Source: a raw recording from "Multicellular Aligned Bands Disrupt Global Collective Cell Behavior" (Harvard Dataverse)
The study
The authors confine primary pig aortic valve interstitial cells to circular collagen islands, nominally 400 µm across, microcontact-printed on polyacrylamide gels of about 20 kPa, and follow how the cells behave as a group. Cell type is inferred from the paper; the files are unlabelled.

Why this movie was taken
It is one of a series of untreated islands imaged about daily on culture days 1-4 in standard medium (DMEM, 10% FBS). Separate experiments used faster time-lapse or calcium depletion. "26-1" is an island number; 26-1 and 26-2 are two islands from one camera field. Grey is 10x phase contrast, about 1 µm per pixel (inferred); no fluorescent marker is shown. The 4 frames are at 0, 27.4 or 27.5 (captions differ slightly between islands), 50.8 and 80.1 h; the first is about 24 h after seeding. Per the paper, medium was changed every 48 h and a caspase dye (not shown) was added before imaging. Single cells cannot be followed between frames. The island was relocated and cropped each day, so focus, contrast and position vary; any black margin is outside the camera field. Background was evened out and one fixed contrast applied.

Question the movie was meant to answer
How do the arrangement of the cells and their coverage of the island compare from day to day, if they change at all?

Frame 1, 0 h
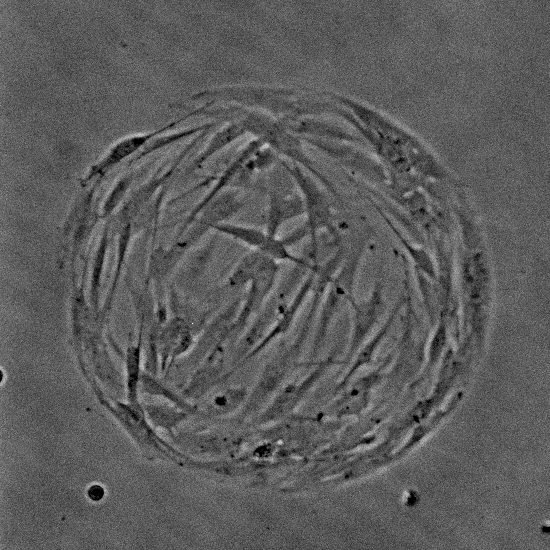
Aortic valve interstitial cells are the fibroblast-like cells that maintain the valve leaflet's matrix, and in culture on stiff substrates many become contractile myofibroblasts. Here they grip a printed collagen disc through integrins, pull on the gel with actomyosin stress fibres, and pull on one another where they are joined by cadherin contacts. Because they cannot adhere to the unprinted gel, the disc edge sets the group's outer boundary. In other confined spindle cells, such an edge guides neighbours to lie along it, while crowding favours parallel packing inside. The daily images test whether this arrangement and the coverage hold, as division, loss, migration and contraction could each alter them.

About a day after seeding, the cells have already spread and organised into a nearly complete circular layer. Elongated cells along the rim curve with the boundary, whereas many in the middle and lower interior run roughly parallel on a diagonal, so the order is not purely circumferential. A few spindle or branched cells cross their neighbours, suggesting some overlap. No large hole is evident, but the smooth patches between cell bodies could be very thin lamellae or small bare areas, which phase contrast cannot separate. The few compact, round bodies off the island are probably unattached or dying cells, or debris.

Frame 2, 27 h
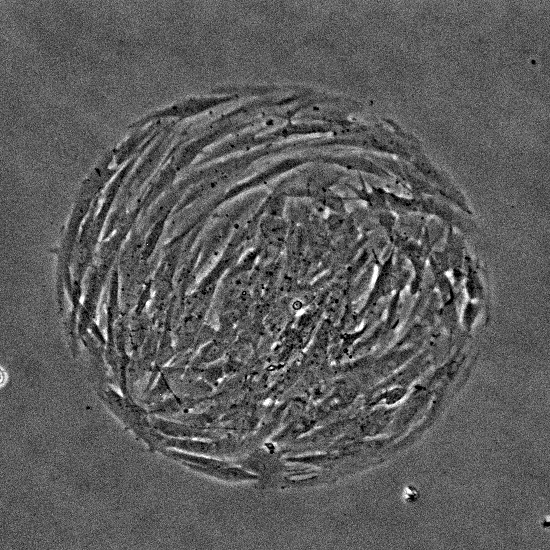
The valve cells have packed the island more tightly, and on its upper and left sides the alignment along the edge now reaches deeper inward. There, long, slender cells lie side by side in several concentric arcs, reaching to about half the island's radius at the upper left, where a day earlier the curved rim was thinner and its cells more loosely spaced. Most likely the cells divided in serum and the crowded spindles aligned with neighbours already guided by the boundary, though no division is caught and migration could contribute. The deepening is one-sided: on the right and lower right, cells follow the rim no better than before.

The centre has not joined this ring. Short and irregular cells crowd it, yet it still carries the diagonal seen at 0 h, at nearly the same angle and no weaker overall. Most of the smooth interior patches are gone, consistent with filling or overlap, although sharper focus may exaggerate the texture. The bright slits near the right edge could be thickened cell margins or narrow gaps. The outline remains circular and essentially covered, so any contractile pull has not visibly detached the group from its collagen.

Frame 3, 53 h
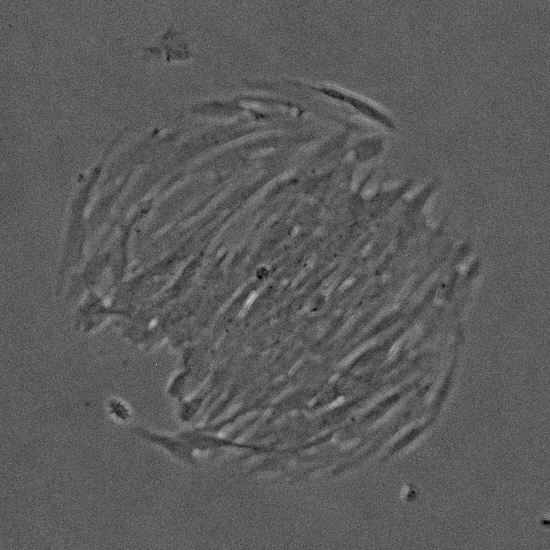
The valve cells have lost cover at two opposite margins, opening bites at the upper right and lower left that reach about 75-85 µm inward and leave a little under nine-tenths of the disc covered. The interior has settled onto one diagonal running between them. The concentric order seen at 27 h did not spread inward. Instead, the centre has become clearly more parallel along nearly the axis it already had, merging with the upper-left and lower-right flanks, where cells still follow the rim.

The bites lie where this axis meets the boundary nearly end-on. A day earlier the upper-right margin was covered by long cells lying close to the rim's direction, so the blunt, scalloped ends now facing that bite either belong to interior cells exposed when the rim band let go, or to rim cells that turned inward. Aligned myofibroblasts pull mainly along their length, so tension along the diagonal probably helped strip these margins. Confined rat fibroblasts turn their rim cells from circumferential to radial within two days, and need both contractility and cell-cell adhesion to do so [PMC8478414]. Retraction itself was not caught, so local death, failing collagen attachment or disturbance at a medium change remain possible. A few slender cells still trace the old rim, and the rounded body in the lower-left bite could be a detached or dying cell. Softer focus blurs fine detail but cannot explain these bare areas.

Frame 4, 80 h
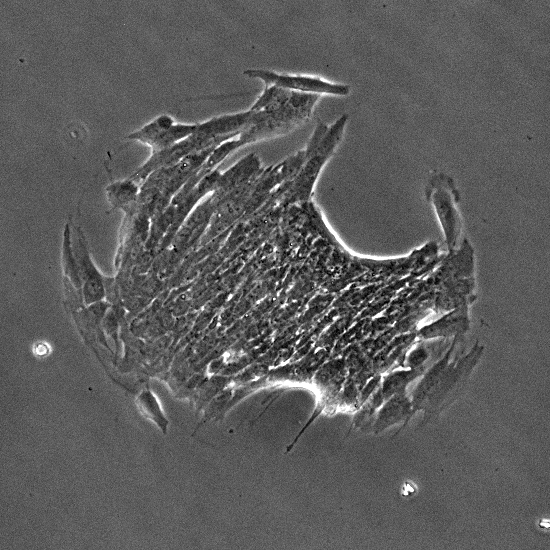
The valve cells have withdrawn much further from their boundary, leaving a compact sheet slung between surviving stretches of rim and covering roughly two-thirds of the disc. The upper-right bite has deepened from about 75 to 130 µm, and its scalloped edge is now a smooth, bright concave arc, as expected when a cohesive, contractile edge hangs between adhesions; an actin cable may line it. Much of the lower margin has also drawn in, by up to about 100 µm, as another arc crossed by thin strands that resemble retraction fibres. The upper-left rim is notched 30-40 µm deep, and near the top a slit has opened between parallel cells, so neighbours have come apart sideways as well. Stretched cells still mark parts of the old outline.

The new losses include flanks where cells had followed the rim, so pulling at the ends of the diagonal cannot be the whole explanation; sideways pulling through cell contacts or weakening adhesion probably contributes. The lower-left bite is partly covered again, its floor some 25-30 µm further out, probably by respreading or migration, so loss is not one-way. The interior keeps its diagonal axis and looks denser, with bright slits between cells, though sharper focus exaggerates this. Local death or collagen failure remains possible.

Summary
Valve interstitial cells grip a collagen disc, pull on it and, probably, on one another; the disc edge confines the group and guides neighbouring cells. At 0 h (about a day after seeding), spread cells nearly covered the disc, curving along the rim, while many in the interior shared a diagonal. By 27 h the layer looked more crowded, probably through division, and concentric arcs had deepened on the upper and left sides around a less regular centre that still carried the diagonal. By 51 h most of the interior lay parallel close to that diagonal, and cover had been lost at two opposite margins where the axis met the rim nearly end-on. By 80 h one bite had deepened into a smooth concave arc, much of the lower margin had drawn in, notches had opened at the upper left, and the other original bite was partly covered again. Contraction overcoming adhesion best fits the arcs and tethered edges, but tension was not measured, and local death, collagen failure or disturbance at a medium change could contribute.

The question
Both arrangement and coverage changed. The cells went from a rim-guided layer with a partly diagonal interior (0 h), to a denser layer with deeper concentric order on one side and the same weak diagonal inside (27 h), to a mostly parallel interior (51 h) whose axis persisted in the remaining sheet (80 h). Coverage stayed nearly complete through 27 h, then fell to a little under nine-tenths by 51 h and roughly two-thirds at 80 h despite local re-covering. The movie answers clearly for large margin losses and broad alignment in this island. It answers only partly for small gaps, overlap and cell density, because focus varies and cells cannot be followed. It does not establish cause. Three other untreated islands show that the outcome varies: one shrank to a strip by 80 h, one lost only part of its margin, and one stayed essentially covered.

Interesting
First, the first bites opened at the ends of the interior axis, and in the two other islands that had lost margin by 51 h the gaps also lay around one or both ends of theirs. Interior order may therefore predict where adhesion fails. The axis at 0 h is a poor guide, since it later shifted by nearly 30° in one of those islands and nearly 40° in the other; the axis at 27 h was within about 16° of the axis at 51 h in all four. Confidence is moderate from so few islands; test across many, alongside traction maps.

Second, the scalloped margin of cell ends at 51 h became a smooth arc by 80 h. The cells may have joined into one tension-bearing edge. The shape change is clear but the mechanism is a guess; stain actin and phosphorylated myosin, and cut the arc with a laser to measure recoil.

Third, cells still sit on the old outline at 80 h, one with a broad, fan-like end beside the deepest bite, and another bite was partly re-covered. Some vacated collagen probably remains adhesive, favouring cell pulling over complete ligand loss. Confidence is moderate; image fluorescent collagen with nuclear tracking and a death marker through retraction and re-covering.

